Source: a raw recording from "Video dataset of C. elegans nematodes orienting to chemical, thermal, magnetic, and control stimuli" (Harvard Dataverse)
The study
The authors film groups of C. elegans in chemical, thermal or magnetic gradients and in control conditions, to compare their migration strategies. Centroids tracked from such movies gave worm positions.

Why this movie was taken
It is one of many replicate assays, not chosen for what it shows. Wild-type (N2) day-1 adults raised at 25 C, nominally 20-30, were placed together in a droplet at the centre of a 10 cm square of agar, at about 23 C in a 0.5 C/cm gradient (20 to 25 C edge to edge), present throughout. Worms can crawl away only once the droplet is absorbed; that time is not recorded. The gradient direction in the image is unknown. Single greyscale USB-microscope view, no fluorescent marker: worms are small bright curves. Only the central ~36 mm is seen (roughly 56 µm/pixel, inferred), so worms may leave or re-enter. 360 frames, 5 s apart, about 30 min (inferred; no timestamps). Body undulations are not resolved and clumped worms merge. Background subtraction dims static features and long-stationary worms and leaves dark halos around clumps. Fixed marks are taken to be plate features or reflections.

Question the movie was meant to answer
How do worms move from the release point over time in a thermal gradient, and do they favour any direction?

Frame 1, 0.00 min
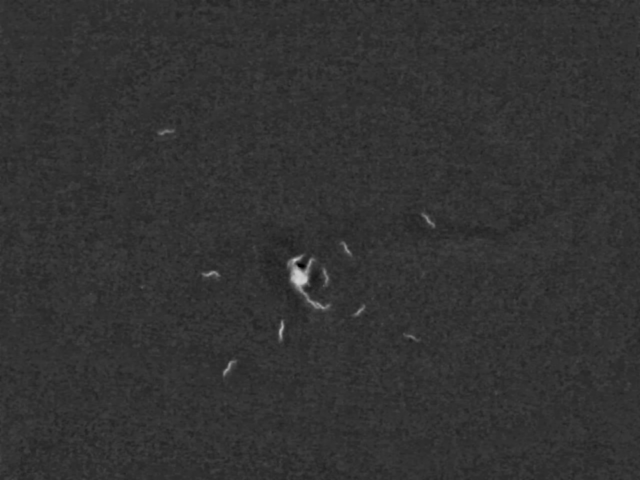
Each bright curve is a young adult worm, whose alternating dorsal and ventral muscle contractions push it over the agar. In other work, AFD sensory neurons detect small temperature changes through receptor guanylyl cyclases and cGMP-gated channels, and compare them with a memory of cultivation temperature (PMC9725164). Through interneurons such as AIY, that signal adjusts how long the worm runs forward and how it reverses and turns. At typical crawling speeds of 0.1-0.2 mm/s, this gradient would change a worm's temperature by at most about 0.01 °C per second. These worms were raised at 25 °C and start near 23 °C, so memory would favour the warm side, although warm-seeking is often weak. Worms taken off food also search locally and then disperse, which could spread them without any thermal guidance.

Some worms are already loose while most stay together. Eight lie separately on several sides of the release point, the farthest about 11 mm away, so at least part of the droplet must have let worms go before filming. Others remain in a dense, uncountable clump, with several strung along a curved tail and one just beside it. The arc may trace the droplet's edge, where surface tension would hold worms, but that is a guess. One frame cannot show headings, a preference, or whether the loose worms are leaving or returning.

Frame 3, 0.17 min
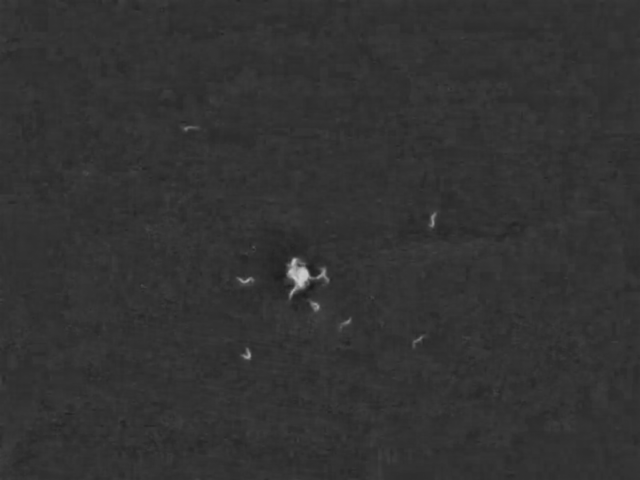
The loose worms are crawling freely, but mostly inward: five of the eight end nearer the release point, and only one clearly farther. Over 10 s the farthest worm travels about 1.4 mm and the one beside the clump about 2 mm (0.14-0.2 mm/s, normal crawling). Both end nearer the release point, and two others reach the clump and merge with it.

Worms approach from several sides, which one thermal direction would not readily explain. Turning back during local search, or attraction to residual liquid or to other worms, is possible, though N2 usually aggregates weakly because of its highly active NPR-1 receptor (PMC6522220).

One worm bends into a V and another near the clump curls up, probably sharp reorientations; in other work, SMD and RIV motor neurons help drive such deep bends. The curved tail breaks up into separately moving worms, which weakens the idea that a droplet edge held them.

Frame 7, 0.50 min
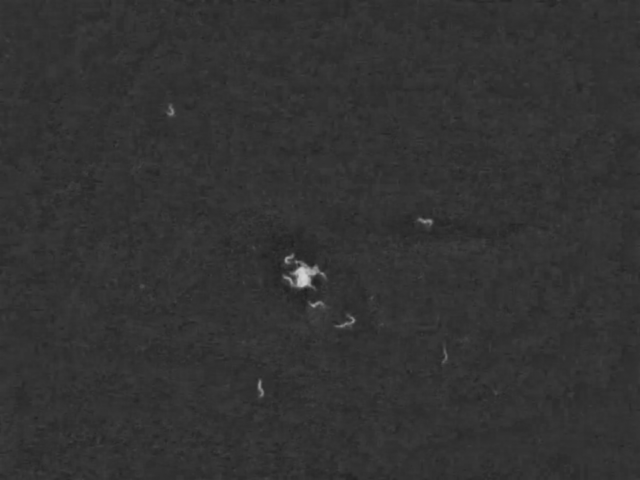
The outer worms are reorienting and taking new headings, so the mostly inward drift pauses. Three end farther out: the farthest worm, the one that had bent into a V, and another beyond the clump. A fourth crawls inward, folds sharply and retraces its path, with almost no net gain. This looks like local search, in which AVA command interneurons are known to drive reversals. Heads are unresolved, so backing up and turning cannot be separated here. The outward paths diverge, giving no evidence of a shared thermal heading.

The worm beside the clump skirts it instead of joining, covering about 4 mm in 15 s (nearly 0.3 mm/s, brisk crawling). It reaches the curled worm, which stays curled for at least 10 s before opening; that is long for one omega turn, so residual liquid may be holding it. Two worms then apparently touch nearby.

Clumped worms keep writhing, and one is nearly free at the edge, but none clearly leaves.

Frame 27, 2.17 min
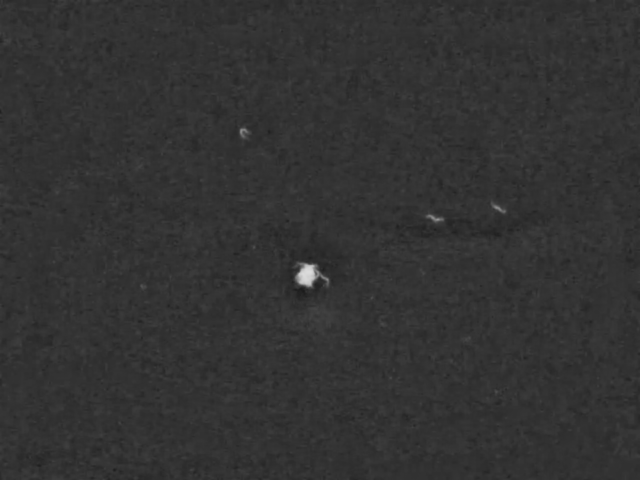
Worms are gathering into a tighter clump rather than spreading out, so the inward movement has resumed. At least six worms were clearly loose at the start, and only three remain beyond the clump's edge. None is seen crawling out of view. The others crawl in from below at ordinary speed and merge by about 1.75 min, though contacts hide identities. The clump also draws in its projecting bodies, with one or two worms repeatedly extending from the same side.

Shared moisture could hold bodies together by capillary attraction, while local search, residual food or ascaroside pheromones could bring worms back. These causes are guesses. Gathering at a mid-gradient point does not look like warm-seeking.

The three loose worms disagree. The farthest ends about 3 mm closer and curls, probably reorienting; another ends about 4 mm farther out, and a third arcs past the clump to join its side of the plate.

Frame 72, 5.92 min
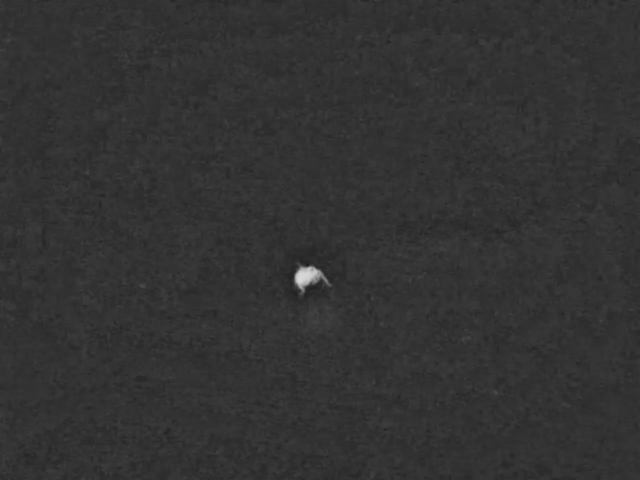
By now every worm in view is in the clump, so no crawler is left to show a thermal heading. Of the three that were loose, one crawls out of view on the far side by about 3.4 min. The one that had come nearer reaches the rim and merges at about 2.8 min. The last wanders round the clump at about 0.15-0.2 mm/s, ordinary roaming with reorientations; it returns from about 4 mm away at 4.67 min, lies along the rim by 4.92 min and merges by about 5.4 min. Both returning worms are held once they touch the group.

The clump stays alive: bodies push out on changing sides, while one projection persists toward the same side, perhaps a worm held by its rear or by a shared water film. None breaks free. A compact, writhing group that holds its place fits worms bound by residual droplet water, and pheromone or contact-driven gathering could add to this, though no liquid is resolved.

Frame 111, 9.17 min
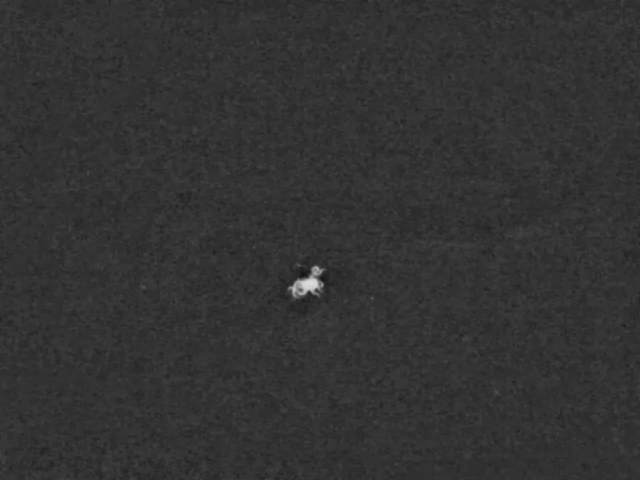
The worms stay together, but they go from a packed mass to a looser tangle of curled bodies, with no free crawlers in view. Up to about 7 min, one fairly straight body still extends from its long-standing side. By 7.5 min that projection has gone, and loops and hooks then ring the clump, ending with one worm coiled at its edge, attached only narrowly. At about 8.8 min a body also stretches out on another side and is drawn back. The group still spans about 2 mm and holds its place.

In other work, worms in liquid swim with C-shaped bends, while crawlers on agar make travelling S-shaped waves (PMC3969370), a change involving dopamine and serotonin. The curls could therefore be bodies bending in a shared water film and confined by surface tension, though frames 5 s apart cannot show swimming, and coiling against neighbours could look similar. If the film is thinning as the droplet soaks in, bodies should work partly free before they escape, as they seem to do here. Such confinement would override thermal guidance, so nothing here shows a preference. A faint arc beside the clump recurs in place and may be a plate mark, not a worm.

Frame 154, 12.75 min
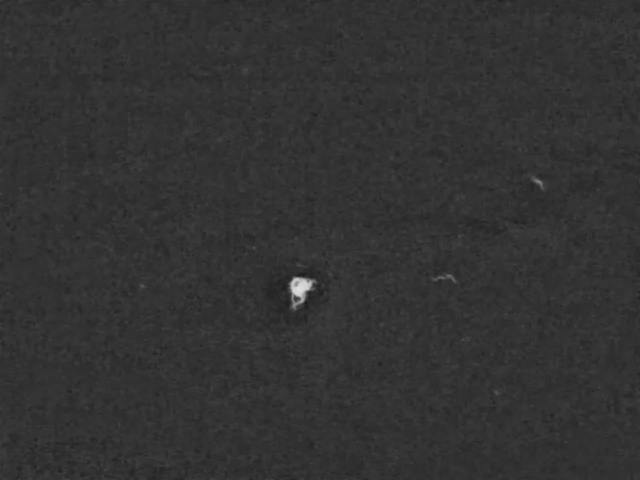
Worms are now escaping, and freed worms crawl normally. The release is foreshadowed at 9.58 min, when one body stretches almost clear of the clump and folds back within 5 s. At 10.92 min the first worm comes off; a second follows at about 11.4 min and a third by 11.9 min. The first reaches about 14 mm out, at roughly 0.2 mm/s. All three are still loose at the end: two of them meet end to end and look like one body.

The remaining bodies are less curled and often stretch out as straighter projections, as if a shrinking water film were loosening its hold, though that is a guess. Escape after a long confinement is what an absorbed droplet should allow, although early free crawlers show that the hold was never complete. All escapees occupy about one quadrant. AFD-guided warm-seeking could do this, but so could one weak point in the film, and three worms cannot decide.

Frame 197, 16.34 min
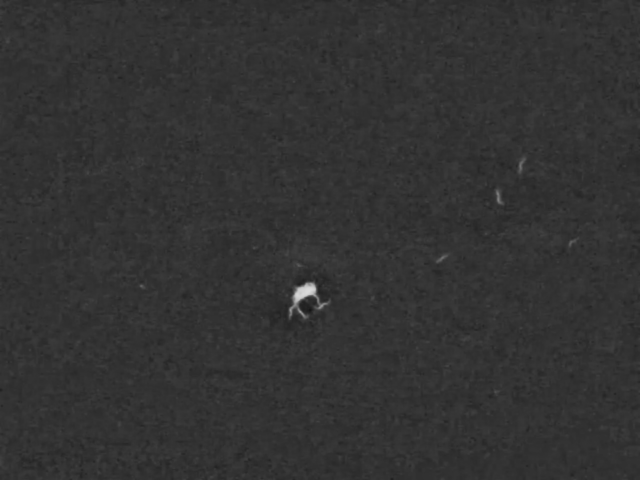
The clump keeps shedding worms, but slowly and reversibly. Three worms are loose at the start, two of them touching end to end, and four at 14.50 min. The farthest then crawls out of view at about 15.0 min, reappears at the edge for some 10 s and is lost again. Another worm comes free at about 15.6 min, so at 15.75 min four roam and a fifth lies beside the clump, on the side opposite the others. That fifth bends back to the rim within 5 s and merges, so being free for about 15 s did not secure its escape. By the end three bodies stretch outward, still attached at one end, as if pulling against a water film or entangled neighbours.

The four roamers end about 8-15 mm out, all on the same side as before. Those in view a long time have not run straight, because 0.2 mm/s would have carried them out; they reorient often, as in local search. Bodies now detach, or nearly do, on different sides, which weakens my single-weak-point explanation. Thermal bias gains a little support, but worms occupied several sides early on, shared trails or odours could also hold them there, and the warm side is unknown.

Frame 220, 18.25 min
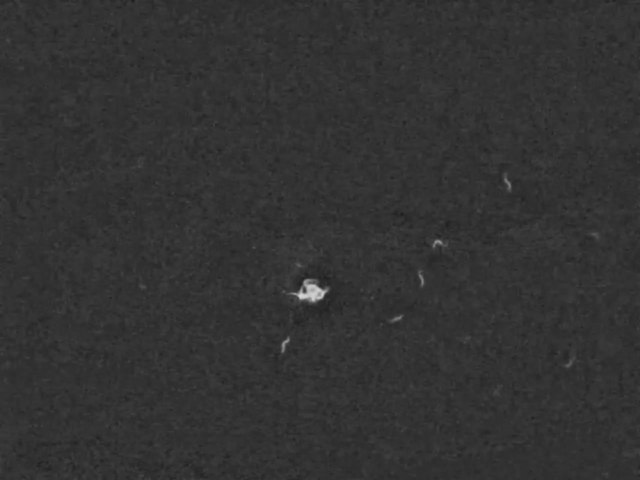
Release from the clump speeds up. Four worms are loose at the start and about eight by 17.0 min, after bodies that had been stretching outward came free on at least two sides. One of two worms that meet just outside the clump apparently rejoins it, so escape is still reversible. The other keeps nearly the same place and S-shape from about 17.3 min, probably a pause or a spell held by moisture.

At least two more worms head toward the side already occupied, crawling at about 0.15 mm/s; two touch end to end and then part, so contact alone does not start a new clump. An outer worm makes a fairly straight run of about 0.25 mm/s and probably leaves view.

Six of seven visible worms end on one side, now fanned beyond the single quadrant I described. Release from several sides followed by a shared side modestly favours guidance, thermal or by odour, but numbers are small. The remaining bodies loop again, weakening my idea that straightening marks a loosening film.

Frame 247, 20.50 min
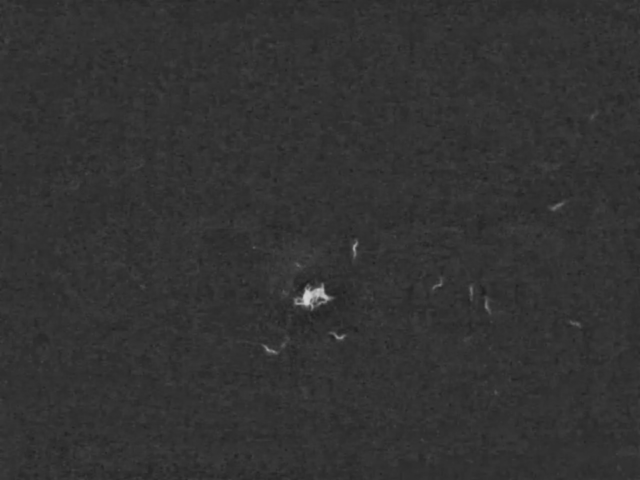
The clump sheds more worms than it takes back, and loose crawlers rise from seven to nine. One freed at about 18.6 min wanders only 2-3 mm away and is back at the rim a minute later. At 19.75 min two bodies reach out side by side, and by 20.17 min two worms lie free there. They then diverge, one at about 0.12 mm/s and the other more slowly. Stretching outward does precede escape here, whatever is loosening the clump.

The worm that had kept its S-shape finally bends sharply by 19.75 min and creeps about 1 mm away from its resting place, where a faint copy of its body remains on the agar. There was no such mark before it stopped, so it probably pressed a groove or left liquid behind. Its two-minute stop was therefore reversible: a behavioural pause or a temporary hold by moisture, not injury.

Six worms now lie 7-19 mm out, all on the favoured side, one of them just come to rest. However, the latest pair also came off on that side, so where worms escape may contribute to the skew, and they add little to the case for guidance I made last time. Outer worms meet and separate again, consistent with local search rather than a directed run, and the awakened worm creeps the opposite way.

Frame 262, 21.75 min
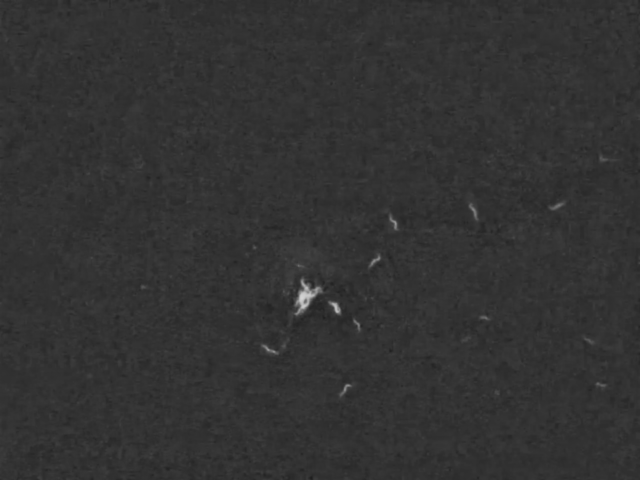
The clump now sheds several worms together. Between 20.9 and 21.5 min bodies stretch out in a joined, branching strand, which breaks within 15 s into two single crawlers and a thick bundle, probably two or more worms still held side by side by moisture or entanglement. Another worm had already left at about 0.2 mm/s, so separate objects rise from nine to about twelve, although one crawler apparently rejoined early on. A previously freed worm passes within about 3 mm of the clump and carries on, so nearness does not compel return.

The strand broke off on the favoured side, so the skew again partly reflects exit position. The passing worm instead runs roughly at right angles to it, and two outer worms meet, part and reorient, one curling tightly, which suggests search rather than steady thermal guidance.

One outer worm has not moved for 75 s, and the awakened worm has also stopped again, in a bent posture, so not every loose worm is roaming.

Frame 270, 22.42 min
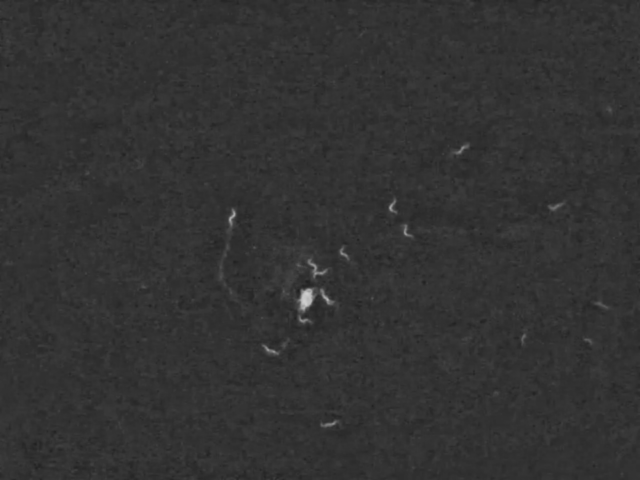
Worms pull away from the clump on several sides at once, leaving a compact core about 1.3 mm long. A body reaching out from its rim at 21.84 min is the worm free by 22.0 min. It sweeps away in a smooth curve at about 0.25 mm/s, leaving a visible track where the agar was unmarked before, perhaps carried liquid or a groove pressed into soft agar. Two worms stretch out on another side and come off still touching, and a third is at least nearly free opposite them. About 14 worms are now loose, up from 12.

The thick bundle did not stay free: it touched the clump again within 5 s, and later only one worm lies there. Detachment is therefore not yet escape.

The sweeping worm heads into the largely empty side, so release in many directions further weakens the case for thermal guidance, although most worms remain on the favoured side. Two crawlers there touch for roughly 10 s and part, while another skirts the clump without joining. The awakened worm and one outer worm still do not move.

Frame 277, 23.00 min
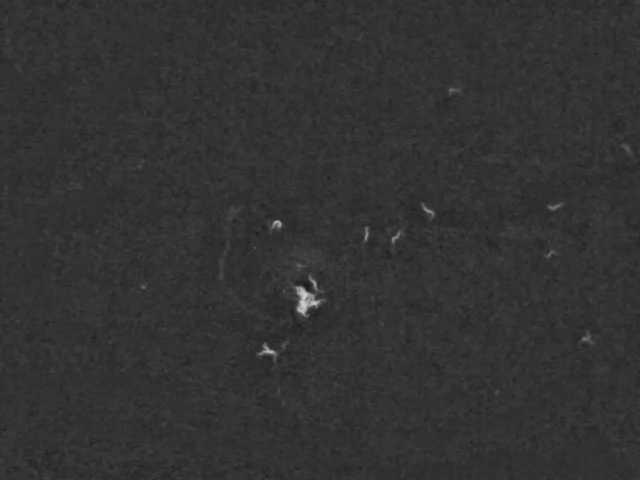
The clump is taking worms back. The two touching worms bend back to its rim by 22.5 min, and by 22.84 min they and the worms loose on two other sides have apparently merged; one body then stretches out again. Roughly 12 worms remain loose. Moisture, odour or repeated turning could cause this recapture.

The worm that had entered the empty side halts for about 15 s, bends tightly, then turns toward the populated side and curls again. Another worm arcs about 6 mm at 0.24 mm/s and touches the awakened worm, staying in contact for at least 10 s. Two outer worms also meet.

The arcing worm leaves a faint track that appears only after it passes. The earlier curved track has not faded, so these marks last on the agar and could be read by touch or odour, though no worm is seen following one. Fresh tracks behind crawlers also confirm that the early gathering was real and not playback in reverse. Nothing here gives evidence of thermal guidance.

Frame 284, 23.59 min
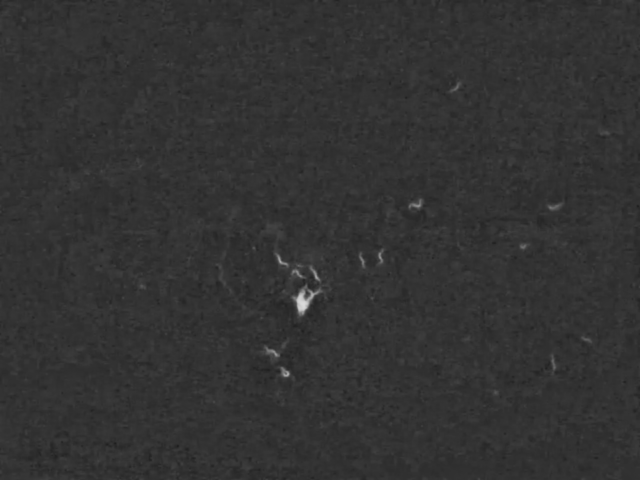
The clump is releasing worms again, while one earlier escapee heads back. A bundle nearly separates within 10 s, rejoins the rim, and by the end two worms lie free there. Loose worms rise from about 12 to 14. Recapture midway fits entanglement or moisture resisting their pull, though neither is visible.

The worm that curled on the emptier side stays bent or looped in place for about 25 s, longer than a single omega turn, so this was probably a bout of repeated turns or a pause. It then straightens and crawls about 1.6 mm toward the clump in 10 s (0.16 mm/s). Odour or chance could explain this return.

Two touching pairs, at the awakened worm and far out, come apart; one partner crawls on from each, the former only about 1 mm before coiling, so contact interrupts but does not bind them. Two crawlers nearer the clump wander with little net gain. Headings still differ, which fits local search better than thermal guidance, although most loose worms remain on the favoured side.

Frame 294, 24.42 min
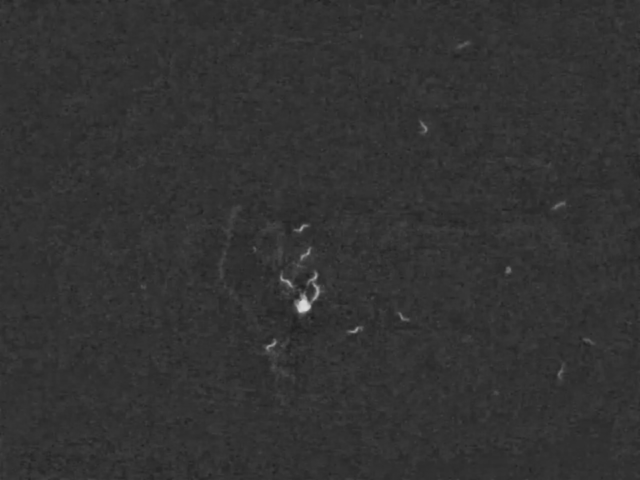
Release and recapture nearly balance now, while free worms search locally in bouts of turning and crawling. The two worms that lay free at the rim fold back into a branching strand by 23.84 min, then bodies reach out there again. By the end at least one more worm seems to have come away, leaving about 13 loose against 14 before.

The returning worm stops about 3 mm short and coils, then stays bent and nearly in place for some 25 s, so the clump did not draw it straight in. An outer worm curls tightly, then runs about 0.2 mm/s for 10 s; another near the clump repeatedly bends and changes heading. These resemble omega turns, though heads are unresolved.

The worm coiled near the awakened one uncoils and passes about 2 mm from the clump without joining, crawling at about 0.18 mm/s with a brief pause, onto the favoured side. One such crossing fits guidance or chance, while the awakened worm and two outer worms barely move.

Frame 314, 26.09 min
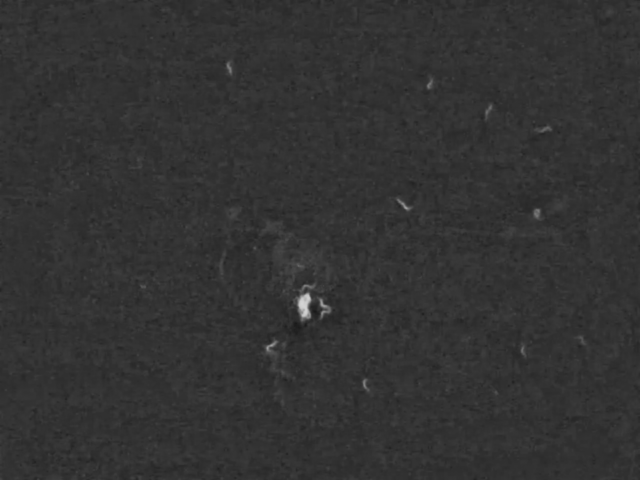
The clump recaptures worms slightly faster than it sheds them, while the free worms take conflicting headings. Loose worms fall from about 13 to 10, plus one or two folded beside the clump. One faint worm lingers at the far corner of the favoured side and crawls out of view at about 25.3 min, so the other missing ones probably rejoined. One worm crawls back to the rim from about 3 mm away, while another near it moves off, curls and doubles back. The core lengthens to about 1.5 mm but still holds its place.

One outer worm makes the longest run here, about 14 mm in 85 s (0.17 mm/s), circling the release point rather than leaving it. A neighbour on the same side soon runs the opposite way for about 5 mm. Another crosses to the emptier side at about 0.2 mm/s, pauses, then moves on, ending 14 mm out. Such opposed runs fit search better than thermal guidance.

One outer worm that had lain still for about five minutes shifts about 1.3 mm and coils, so its rest too was reversible. The awakened worm stays put.

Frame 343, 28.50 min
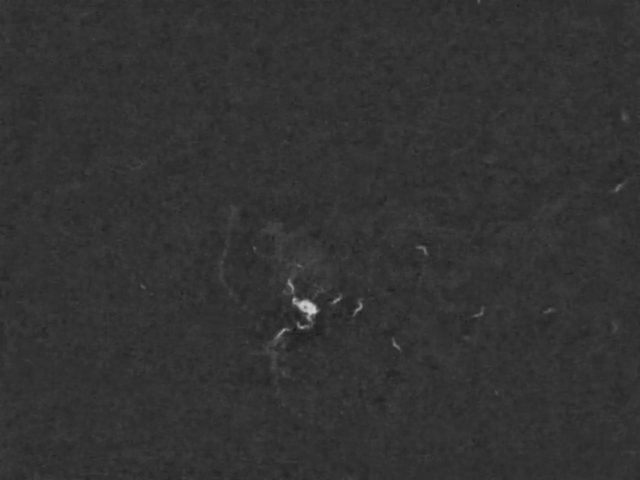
The clump feeds worms onto the plate about as fast as others crawl out of view, so roughly ten remain loose. Bodies stretch out repeatedly on the favoured side; one loose there at 26.92 min is apparently back at the rim 25 s later, yet by 28.50 min two lie free there. Two more bodies still reach from the rim on other sides. Release thus remains slow and reversible, as expected if moisture or entanglement resists the worms' pull.

The 14-mm worm on the emptier side leaves view by 26.6 min at about 0.15 mm/s. One reappears near that edge at 27.5 min and skims along it, so a worm out of view is not necessarily gone. At least three worms also leave from the favoured side, at about 26.8, 26.9 and 28.3 min. The outer worm that had rested for minutes now wanders, then apparently runs about 7 mm inward in 50 s, fastest at about 0.2 mm/s. Its continuing search does not suggest a steady thermal heading, and exits from both sides make the remaining skew unreliable.

The awakened worm folds tightly, then straightens and shifts about 0.8 mm, so it is still active.

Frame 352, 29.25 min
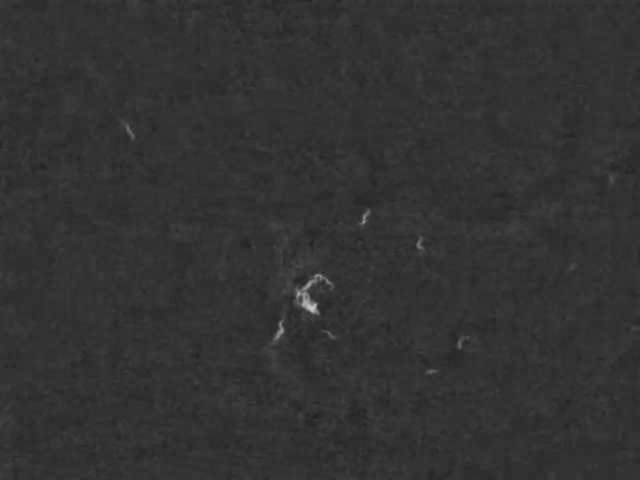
The clump loosens quickly near the end, while outer worms keep making independent turns and runs. It is compact at 29.0 min; within 15 s it opens into loops, with a joined arch of bodies reaching toward the favoured side and one worm free below. Another body leaves the clump at 29.17 min and reaches the worm resting beside it, after which the two appear to lie together. Fewer bodies may now overlap, but earlier recaptures warn against calling this final release.

Of the two worms just freed at the rim, one bends back and merges within about 30 s. The other moves off with a brief pause, so similar starting points do not fix the outcome.

A worm enters from the emptier side and runs about 6 mm inward at 0.17 mm/s, laying a faint track behind it. Two outer worms converge, touch and part within 5 s, while a third stays nearly in place, changing only its bend. These differing courses fit search better than shared thermal guidance, without excluding a weak bias.

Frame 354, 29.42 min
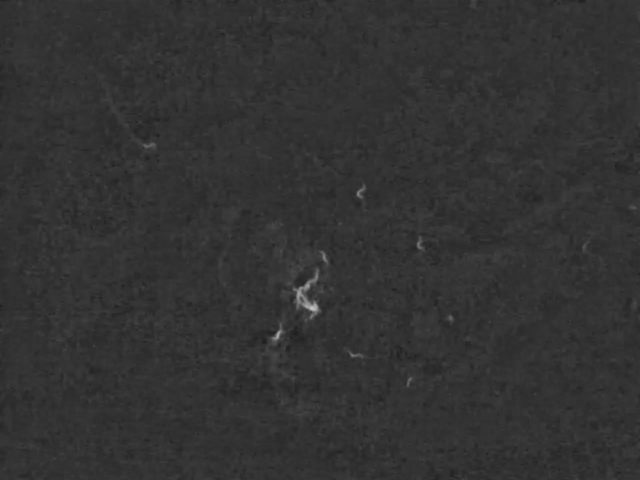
The clump releases another worm as its linked bodies pull apart. Within 5 s the arch breaks: its outer worm comes free and crawls on at about 0.1 mm/s, while the worm behind it stays stretched from the rim. The core opens into a thin V with a new projection at its lower end, so fewer bodies overlap. Worms crawling in different directions probably overcame a weak bond of moisture or entanglement, and the earlier recaptures mean that this one may also be reversible.

The worm freed below has not been drawn back; it moves away at nearly 0.2 mm/s. The worm on the emptier side still comes inward at about 0.14 mm/s, but curves, extending its track behind it.

The two outer worms that had touched now separate: one crawls off at about 0.14 mm/s, while the other straightens and then becomes a compact spot, probably a fold or tight turn. One nearby worm stays still. These courses again suggest independent search, though 10 s cannot exclude a weak thermal bias.

